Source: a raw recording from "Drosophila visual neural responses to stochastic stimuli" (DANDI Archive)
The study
The authors image neurons of the motion-detection circuit in the optic lobe of living fruit flies during visual stimulation. They alter ion channel expression in single cell types to ask how the timing of inputs to the direction-selective T4 and T5 cells sets the speed tuning of motion detection.

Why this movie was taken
It is one of many recordings made to compare responses of a cell type with and without channel manipulation. This female fly has RNAi against the potassium channel slowpoke in Mi1, a medulla neuron that excites T4; other flies in the set are controls or overexpress slowpoke. Mi1 neurons carry GCaMP6f (single grey panel, brighter when calcium rises; two-photon, 930 nm). The session used visual stimuli, but what was shown during this clip is not stored. The excerpt (raw frames 7603-8382 of 11577) lasts 59.69 s, 195 frames, each averaging 4 raw frames (about 0.31 s at the stated 13 Hz; the series header says 3 Hz, taken to be an error). Stored frames appear motion-corrected, so black margins and jumps may occur; stripes or uniform flicker are probably stray stimulus light. 1 px smoothing, fixed contrast, no bleaching correction; scale not recorded; view may be rotated or mirrored. The clip was not chosen for its content and may be uneventful.

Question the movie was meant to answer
Does GCaMP6f fluorescence in these Mi1 neurons change over the clip, and if so where, when and how fast?

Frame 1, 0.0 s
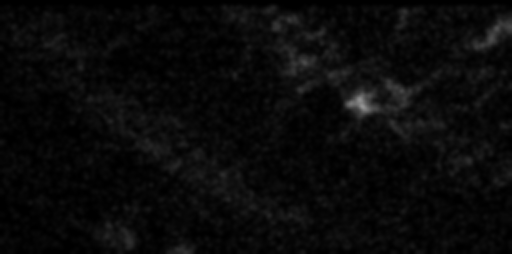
Mi1 neurons repeat once per visual column across the fly's medulla, each running through the layers with input arbors in M1 and M5 and output in M9-10. From other work, light increments reduce glutamate release from the lamina neuron L1 onto the M1 and M5 arbors; relief of that inhibition, together with GABAergic inhibition in the circuit, gives Mi1 its response to light onset (PMC6845231). Mi1 then depolarizes and releases acetylcholine onto T4 dendrites in M10. Voltage-gated calcium entry accompanies that depolarization, so GCaMP6f reports it, though more slowly than voltage itself. Slowpoke is a potassium channel opened by depolarization and calcium together. Knocking it down could weaken repolarization and alter the size or duration of Mi1 responses, and so the timing of the input T4 compares with its other inputs, but one fly without a control cannot show that.

At this moment most Mi1 processes carry little GCaMP signal. One compact, irregular arbor stands out, with weaker neurites and patches beside it and a faint diagonal band of neuropil some distance away, probably another layer of Mi1 arbors. The bright spot may hold more calcium, express more indicator or simply lie better in focus; a single frame cannot separate these. The layers cannot be assigned with confidence, and only changes over time will reveal activity.

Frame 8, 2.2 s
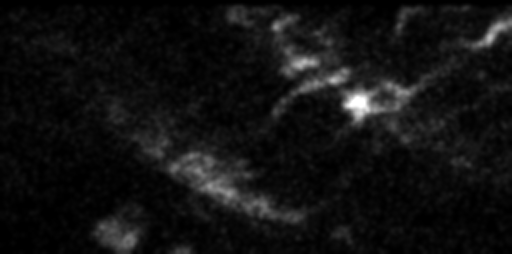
Mi1 arbors in several columns brighten together, partly perhaps through calcium entry under shared excitatory drive such as a light increment reaching many columns through L1, though the stimulus is unknown. After a brief brightening near 0.3 s and a drop by 0.6 s, the compact arbor, its looped neurite and neighbouring branches recover slowly until 1.5 s, then gain two- to threefold by 2.2 s. The distant band of arbors joins mainly in the last two steps, and part of its length gains about fourfold, more than anything else, which is the best sign of calcium here. Gaps between processes stay dark, so uniform stray light is not the cause.

Focus is a strong rival explanation. A rounded patch beyond the band, perhaps a cell body, gains about 2.6-fold in the same two steps, nearly as much as the arbors, although somata usually follow fast activity weakly. The dip at 0.6 s also takes nearly everything down within one sample, and a fine curved neurite and texture in the band sharpen as they brighten. Brain movement along the optical axis therefore probably contributes to both the dip and the rise.

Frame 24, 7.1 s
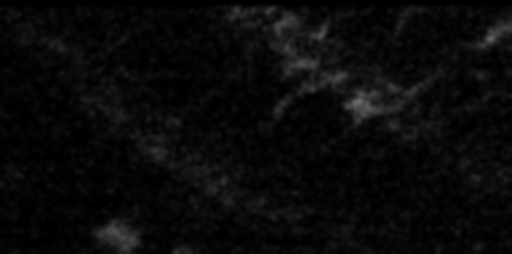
Mi1 calcium probably rises and falls repeatedly in several columns together, as shared visual drive through L1 could produce. The compact arbor and nearby branches peak at 2.5 s, lose nearly half by 3.1 s, climb back to the display ceiling by 4.3 s, halve again by 4.9 s, brighten strongly by 6.2 s and fall to about a third by 7.1 s. Falls spread over 0.6 to 0.9 s are compatible with GCaMP6f decay once calcium entry ends; the one at 3.1 s, mostly within one sample, is quick for it.

The dip at 3.1 s still favours calcium over focus: the arbors and the band lose some 40 to 45 percent in that step and the rounded patch only about a quarter, with the looped neurite and curved branch still sharp. The distant band does not simply follow, since its most active stretch moves from its middle at 2.2 s to nearer one end by 3.4 s and stays there through 6.2 s, perhaps as different columns are driven. From 3.1 to 6.2 s the rounded patch stays steadier than the arbors, arguing against a uniform change in illumination. At 7.1 s, however, the patch has halved too and the loop blurs, so movement probably deepens that last drop.

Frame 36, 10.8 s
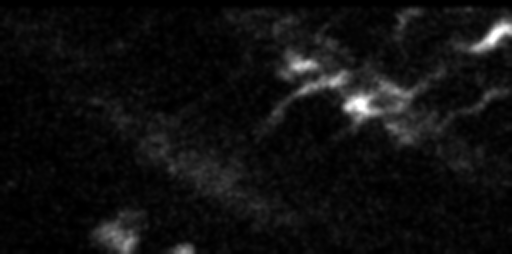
Mi1 calcium may rise again in neighbouring columns after about 3 s at a low level, but the imaged plane is moving as well. Apart from a brief partial rise at 9.2 s, the compact arbor stays weak from 7.1 to 10.2 s, then brightens nearly threefold by 10.8 s with its loop and the curved branch. GCaMP6f can rise this fast. Over the same two steps, though, the rounded patch more than doubles and a ring with a darker centre appears beside it, so refocusing could explain much of the gain. The distant band gains only about a third, so the regions do not brighten in one proportion: either calcium enters mainly the upper arbors, or the plane returns at a tilt.

The arbor next to the curved branch gains proportionally more at 9.2 s, but the compact arbor peaks in the same sample, so no order between columns can be read.

Meanwhile a thick neurite at the far side is bright from 8.0 to 8.6 s while the arbor stays dim and the rounded patch fades, and it is brighter still at 10.5 s. That could be local calcium, but the loop's shape also shifts, another thin neurite appears and a second round body beside the patch brightens, so axial movement probably contributes.

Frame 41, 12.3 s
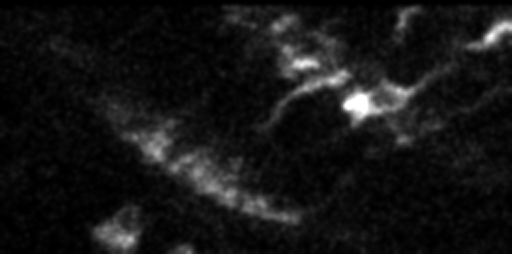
Mi1 arbors along nearly the whole distant band probably take up calcium together, as a shared light-driven input through L1 would produce. After 10.8 s the compact arbor and its neighbours sag to a moderate level rather than collapsing, and the band stays faint through 12.0 s. By 12.3 s the band has brightened nearly fourfold in one sample and resolves into a row of clumps, perhaps arbors of successive columns, while the compact arbor almost doubles to the display ceiling. Calcium entry at many columns could do this within 0.3 s.

The rounded patch beyond the band gains only about half and the second round body beside it about a tenth, so the band's gain far exceeds any common change in focus or light. Yet the patch now shows a darker centre and the band's texture sharpens, so an axial shift may add to the rise.

That hollow hints at a cell body with indicator excluded from its nucleus. Mi1 somata lie outside the distal medulla, so the band beside it is probably M1 and the upper arbors M5, the two layers where L1 contacts Mi1; the output arbors onto T4 would then lie beyond the field.

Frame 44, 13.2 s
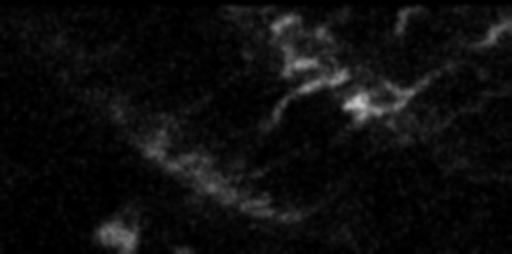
Mi1 calcium is probably being cleared after the shared rise, as voltage-gated entry slackens and pumps and buffers take over. The distant band fades in steps from 12.3 s and has lost much of its brightness by 13.2 s. The compact arbor still looks near its peak at 12.6 s, though it sits at the display ceiling, which could hide an early decline; it then drops clearly by 12.9 s and again by 13.2 s. A decay spread over several tenths of a second fits GCaMP6f in other neurons, but without a control it says nothing about slowpoke loss.

The loop and curved branch stay recognizable while dimming, and the band keeps its oblique outline, so this fall looks more like calcium than the blurred collapse at 7.1 s. The rounded patch dims less, and an arbor tip near the curved branch brightens slightly at 13.2 s, arguing against uniform light loss. A fine process below the compact arbor shows at 12.6 and 12.9 s, then fades, so small axial movement may still contribute.

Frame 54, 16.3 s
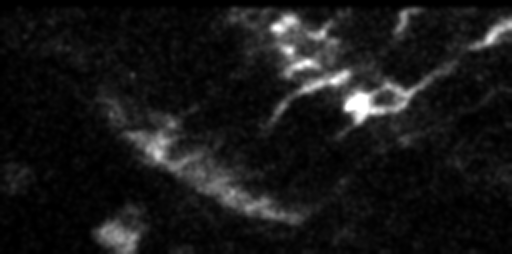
Mi1 calcium probably falls to a low point, then rises again in two stages that favour different regions, as renewed drive through L1 could produce. The compact arbor keeps dimming until 14.5 s, while the arbors beyond the curved branch and the band already flicker up at 13.8 s and fall back. By 15.1 s the compact arbor has nearly tripled and the band has gained about threefold, with one end of the band at its brightest of the whole interval. The compact arbor then eases until 15.7 s and climbs by half to the display ceiling at 16.3 s. Its loop nearly doubles in that last step and the far neurite more than doubles, but the band gains modestly. Calcium in the two layers therefore probably does not move in proportion.

The rounded patch also brightens, by about half in the first stage and a fifth in the second, so focus or light adds something to both rises but cannot supply the larger gains. The fine process below the arbor reappears as the arbor brightens, so its earlier fading, which I linked to movement, may partly have been calcium in the same neuron.

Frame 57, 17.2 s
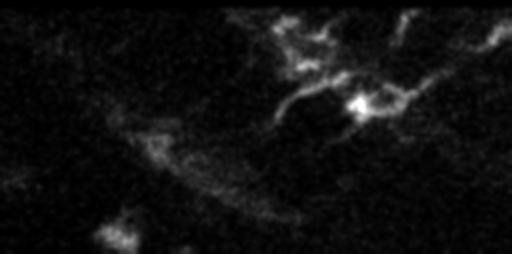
Mi1 calcium probably stays raised for about half a second and then starts to clear in many columns together, as it would if voltage-gated entry outlasted the initial rise and then slackened. The compact arbor remains at the display ceiling through 16.9 s, which could hide an early decline. Its loop and the curved branch, which are mostly below that ceiling, also hold most of their brightness until then. By 17.2 s these processes, the arbors beside the curved branch and the distant band have all dimmed, with the band losing roughly half its signal after only a modest earlier decline.

The curved branch and loop keep their outlines and the rounded patch barely changes, so falling calcium explains this better than lost focus or illumination. The fine process below the arbor, however, is traceable farther at 17.2 s, so a small axial shift may contribute. The delayed fall resembles the one after 12.3 s, but without a control it cannot be tied to slowpoke loss.

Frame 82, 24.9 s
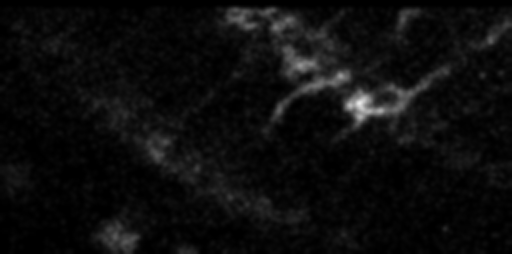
Mi1 calcium probably clears briefly, then is repeatedly renewed in the compact arbor for about six seconds before signal declines across several columns. The arbor halves by 17.5 s from its earlier ceiling, recovers from 18.2 s and stays bright through 24.6 s, often at the display ceiling, broken by a clear dip at 20.3 s and a smaller one at 23.1 s. Those dips suggest a train of entries rather than one sustained response, though the rounded patch dims somewhat in each. The distant band stays weak or moderate, rises strongly along most of its length from 21.8 to 22.8 s, and then fluctuates near one end while the rest falls back. The two layers may therefore load and clear calcium differently, though saturation could hide changes in the arbor.

Between 24.3 and 24.9 s the arbor loses about a third, its loop and the curved branch some 40 percent, and the rounded patch the same 40 percent, so this decline cannot be told from a shift of focus or light even though outlines stay sharp. Only the band falls further, by about half. Arbors at the tissue edge emerge by 23.7 s and fade less completely. A fine oblique neurite, traceable between band and upper arbors from about 19.4 s, is probably a Mi1 axon linking two layers, brought into view by calcium or a small axial shift.

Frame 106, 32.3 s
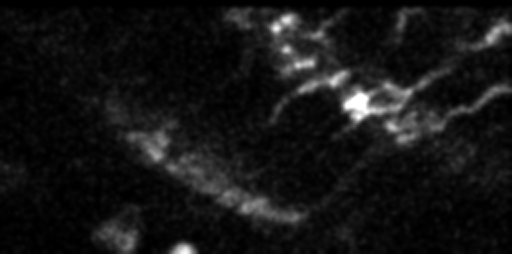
Mi1 calcium probably surges twice here, separated by several seconds of weak signal, and the imaged plane shifts between the surges. From a dim state at 25.5 s the compact arbor, the arbors near the curved branch and the distant band brighten two- to threefold by 26.2 s. The rounded patch nearly doubles too, so refocusing probably adds to that rise. The fall is cleaner: by 27.4 s the band has lost some 60 to 75 percent while the patch loses about a fifth, which favours calcium clearance. The compact arbor dips at 26.5 s and rebounds at 26.8 s before declining, whereas the band hardly rebounds, so the upper arbors may receive a second brief entry.

The low phase is less clean. From 28.6 to 31.1 s the rounded patch nearly disappears and the curved branch blurs out, while a round body beside the patch, probably another Mi1 soma, brightens. Axial movement must therefore explain part of this dimming.

By 32.3 s most processes brighten strongly and sharpen, so calcium and refocusing probably combine. An arbor and neurite beside the loop, already faint during the low phase, become distinct. A fine process now runs from the band's end toward that arbor, supporting the idea that Mi1 axons link these two layers.

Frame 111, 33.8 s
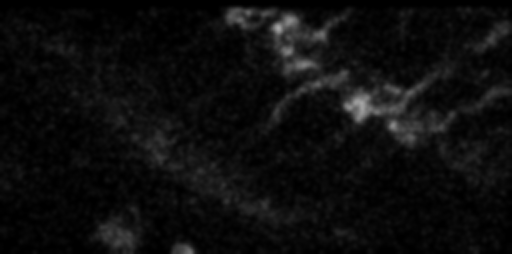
Mi1 signal falls in two stages with a partial recovery between them, and calcium probably accounts for the differences between regions rather than for the whole sequence. The compact arbor and curved branch dim by 32.9 s, partly rebound at 33.2 to 33.5 s, then drop by about a third at 33.8 s. In the distant band the first fall is deeper, to about half or less. One stretch of it then regains about half while the rest recovers nothing, so different columns may receive a brief renewal of drive through L1 while others keep clearing. The arbors at the tissue edge go their own way, brightening through 33.5 s as others dim.

The rounded patch and the bright probable soma lose 30 to 40 percent in the first stage, nearly as much as the arbors, and 35 to 43 percent in the single step at 33.8 s, at least as much as most arbors. Somata usually follow such fast changes weakly, so axial movement or a change in light probably contributes to both falls and may explain most of the last one. The link between band and upper arbors fades too, from lower calcium or a shifted plane.

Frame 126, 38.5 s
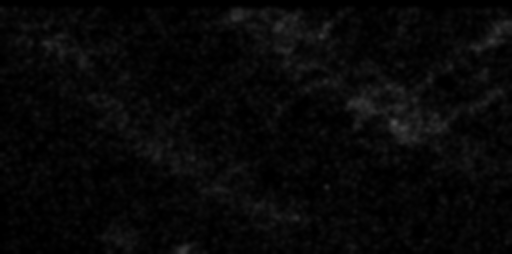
Mi1 calcium probably recovers modestly, holds for about two seconds, then falls in many columns together, as it would if shared excitatory drive ended. The compact arbor brightens by 34.5 s, stays bright at 35.4 s and declines gradually by 36.9 s, whereas part of the arbors beside the curved branch stays bright until then. Columns may therefore clear calcium at different times. The distant band gains little, and its clearest stretch shifts toward one end.

Nearly every process then loses much of its signal by 37.5 s and is close to background by 38.5 s. A fall over several tenths of a second suits GCaMP6f, but the rounded patch and probable soma fade too, and the loop blurs by the end. Axial movement or lower illumination must be considered for this collapse, so it cannot be read as a pure calcium decay. Movement also affects the earlier phase: the curved branch dims at 34.5 s as the arbor brightens, while the fine process below it reappears.

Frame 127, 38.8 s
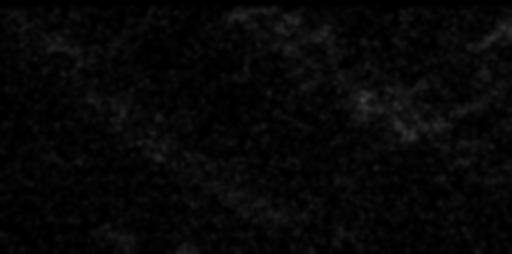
Mi1 signal stays near its low point, with no sign yet of renewed calcium entry. The compact arbor and the patch beside it dim only slightly further after 38.5 s, and the distant band remains faint. The steep phase of the collapse is therefore over. What remains may be mostly resting GCaMP6f fluorescence, although residual calcium could still be clearing. All the main arbor regions keep a trace of signal, with the compact arbor still among the strongest and the band still an oblique strip, but so diffuse that part of it may be light from processes lying out of focus.

The rounded patch and the probable soma beside it are both nearly lost, which low calcium alone should not do to two cell bodies. The compact arbor's fine outline changes within this single sample, and the faint arc between it and the upper arbors, probably the curved branch, is almost gone. So few photons make such texture unreliable, but the plane has probably moved or the excitation weakened. This low level therefore cannot be taken as a calcium baseline, nor its depth linked to slowpoke loss.

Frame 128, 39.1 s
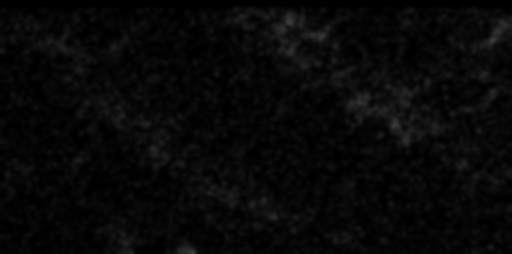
Mi1 signal remains near its low point, without a clear new entry of calcium. The compact arbor and the patch beside it are still weak and change mainly in fine texture, while the distant band stays a faint oblique strip. The arbors near the curved branch look slightly brighter and more clumped than at 38.8 s. That could be the first sign of returning excitation in a few columns, but the gain is small for one sample with so few photons, and a round body beyond the band, probably a soma, gains more in proportion. A slight axial shift or noise would explain both equally well.

The low state has now lasted from about 37.8 s. Because the rounded patch is still nearly lost as well, the state need not mean that calcium entry is weak across these columns; the plane may simply lie off these processes. A rise would point to drive through L1 only if it continued with outlines unchanged and without the cell bodies brightening alongside.

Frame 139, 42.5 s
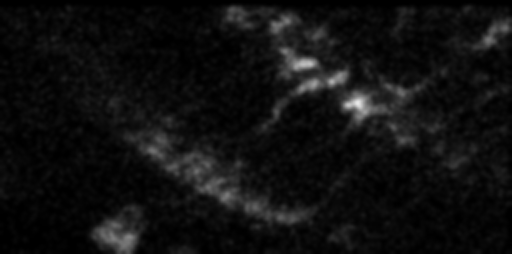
Mi1 arbors brighten in two bouts while the imaged plane returns toward its earlier depth, so renewed calcium entry is likely but cannot be measured here. The slight gain at 39.1 s does continue: the arbors beside the curved branch brighten about fivefold by 40.3 s, while the compact arbor hardly changes. The curved branch and the rounded patch rise with the first group, however, and fall with it by 41.2 s. A tilted plane reaching that group first explains this as well as an earlier drive to those columns.

From 41.2 to 42.5 s the compact arbor, the distant band and the rounded patch all brighten four- to fivefold, and the curved branch and its neighbours more. The branch's course hardly changes over the last step, but an equal gain in a probable cell body means that refocusing must account for much of this rise, and of the preceding low state. The probable soma beside the patch stays dim throughout, as expected if the plane returns to the depth where the patch is sharp. Arbors near the curved branch exceed the common gain, which is the best hint of real calcium entry.

The faint process between the band's end and the compact arbor reappears, again consistent with a Mi1 axon joining two layers.

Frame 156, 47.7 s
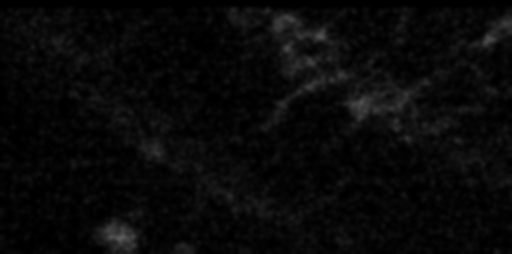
Mi1 calcium probably surges across many columns, then stays elevated or is renewed in the upper arbors while the distant band falls back. Both regions dip at 43.1 s, the band by nearly half and the arbors by a third or more, recover in steps and peak together by 44.3 s. The rounded patch loses only about an eighth at that dip, which favours calcium over focus or light. Arbor and band dim together again by 44.9 s. The arbor and its neighbours recover by 45.2 s and stay bright through 47.1 s, but the band declines to a weak level. The curved branch and loop remain recognizable and the patch is nearly steady, so calcium explains this split better than illumination or gross defocus. If the two regions are layers of the same Mi1 neurons, local differences in calcium entry or clearance could separate them; a tilt of the imaged plane could too.

Between 47.1 and 47.7 s the compact arbor falls to about a quarter and nearly every process collapses. The curved branch is still traceable, which suits calcium clearance, but the loop blurs and the patch falls to about half. Axial movement therefore probably deepens this fall, as it did in earlier collapses.

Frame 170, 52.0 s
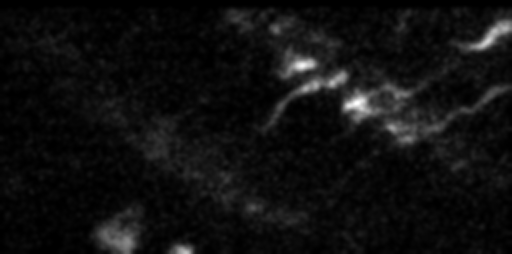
Mi1 calcium probably rises twice in the upper arbors after a low phase, as renewed drive through L1 could produce. The compact arbor and the arbors beside the curved branch stay weak through 49.2 s, climb from 49.5 s to a peak at 50.2 s, fall by 51.4 s, then reach their strongest signal of this interval at 52.0 s. In the first rise the rounded patch and the probable soma brighten some 2.5- to threefold, almost like the arbors, so focus probably accounts for much of it. In the last step from 51.7 to 52.0 s the compact arbor gains about 2.7-fold and its neighbours twofold, while the soma and the arbor beside the loop gain only a fifth to a third. That step, with the curved branch and loop keeping their course, favours calcium entry.

The plane has nevertheless moved. The probable soma becomes progressively clearer until 51.1 s, and the arbor and neurite beside the loop emerge from 49.2 s and stay distinct at 51.4 s while the compact arbor dims. The same structures stood out near 32.3 s, so the brain probably returns toward that depth.

The distant band gains only a little, diffuse signal. Its Mi1 processes may be less active, or may lie poorly in this plane. The far neurite doubles at 48.3 s, with a weaker gain beside the curved branch but none in the compact arbor, which either local calcium or the shift could explain.

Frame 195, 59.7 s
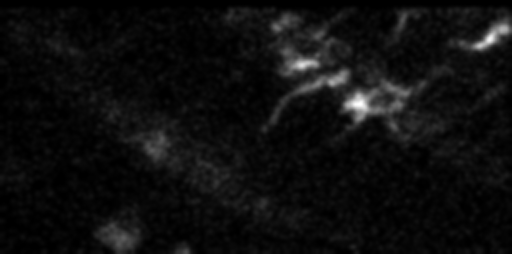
Mi1 calcium probably surges across both regions together, persists longest in the compact arbor, then nearly all processes collapse before the upper arbors recover. After a dip at 52.3 s, the band gains about 3.5-fold and the compact arbor more than twofold by 53.2 s, within the same samples, and the tissue-edge arbors join. The rounded patch gains about 65 percent and the probable soma nothing, so calcium entry explains this surge better than focus. The band then declines from 54.2 s while the compact arbor, despite dips at 54.5 and 55.4 s, returns to the display ceiling at 56.0 and 56.9 s with its loop, so the two regions again do not move in proportion. The curved branch and the patch stay comparatively steady over that stretch.

The probable soma fades from 53.2 s, and the arbor and neurite beside the loop from about 54.5 s, as the plane drifts away from the depth seen at 52.0 s. The collapse begins at 57.5 s and takes the patch to half by 57.8 s, so movement or light probably deepens it, though the curved branch stays traceable. By 59.7 s the upper arbors recover about twofold or more while the patch gains a third, but the band mainly regains one clump.

Across the clip, Mi1 calcium probably rises repeatedly within a second or less, at irregular intervals; axial motion prevents reliable decay times, and slowpoke's effect remains untested.

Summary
Mi1 neurons relay light-increment signals through the medulla to T4. From other work, light reduces L1's inhibitory glutamate release onto Mi1 in M1 and M5, GABAergic inhibition also shapes the response (PMC6845231), and calcium entering the depolarized cell brightens GCaMP6f. Slowpoke channels would normally help end that depolarization.

Here, probable cell bodies lie just beyond the distant band, and fine axons run from the band to the upper arbors, the same order seen in a control fly. The band is therefore probably M1 and the upper arbors M5; the M9-10 output onto T4 would lie outside the field. The arbors begin dim at 0.0 s, then probably gain and clear calcium repeatedly. The upper arbors peak near 2.5, 4.3, 6.2, 10.8, 12.3, 16.3, 26.2, 32.3, 44.3, 47.1, 50.2, 52.0, 53.5 and 56.0 s and stay mostly bright from 18.2 to 24.6 s. The band joins strongly near 2.5 to 4.3, 12.3, 15.1 to 16.9, 22.5, 26.2, 32.3, 42.5 to 44.3 and 53 to 54 s but weakly at 10.8, 50.2 and 52.0 s. Between surges most processes fall close to background, most deeply from 37.8 to 39.1 s. The probable cell bodies rise and fall too, some almost tenfold, so the imaged depth or the light also changes and much of the slow brightening and dimming is not calcium.

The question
Partly. GCaMP6f fluorescence clearly changes, most in the compact arbor, the loop, the curved branch and its neighbouring arbors, and intermittently in the band. The steepest rises take one or two samples (about 0.3 to 0.6 s), and many falls lose half or more within 0.3 to 0.9 s. Calcium is best supported where arbors change far more than the cell bodies: the band's nearly fourfold rise at 12.3 s and its halving by 13.2 s, the threefold rise from 14.5 to 15.1 s, the band's halving from 16.9 to 17.2 s and fall from 26.2 to 27.4 s, the band's decline from 45.2 to 46.8 s, and the rises at 52.0 and 53.2 s. The rises at 2.2, 10.8, 26.2, 32.3, 42.5 and 50.2 s and the falls near 7.1, 24.9, 33.8, 37.5, 47.7 and 57.8 s are mixed with axial movement or possible illumination changes. Saturation hides some peaks and early decays. The movie cannot reveal slowpoke's effect: stimulus times are missing, two control flies of the set also fluctuate irregularly over seconds, and another fly with the knockdown is much calmer.

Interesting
First, the band and upper arbors often diverge, as at 26.5 to 26.8, 44.9 to 47.1 and 54.2 to 56.9 s. Calcium entry or clearance may differ between M1 and M5. Confidence is moderate for the divergence and low for its cause, since tilt or different columns would also do it. Volumetric imaging of single Mi1 neurons with a calcium-insensitive red marker would test this.

Second, a probable cell body brightens and dims with the arbors, far more closely than somata do in two control flies. Movement is the likeliest reason, but real somatic calcium is possible. Confidence that this signal limits the calcium reading is high. The same red marker would separate the two. The apparent lead of the arbors beside the curved branch at 40.3 s probably reflects this movement, because the cell body rises with them; across the clip no consistent lead between columns appears.

Third, surges recur irregularly, a few seconds apart, without a fixed rhythm. They could be stimulus responses, changes in the fly's arousal or brain movement. Confidence that they recur is high, but low for any cause. Recording in darkness while tracking behaviour and focus, then comparing control and slowpoke-RNAi flies, would separate these.

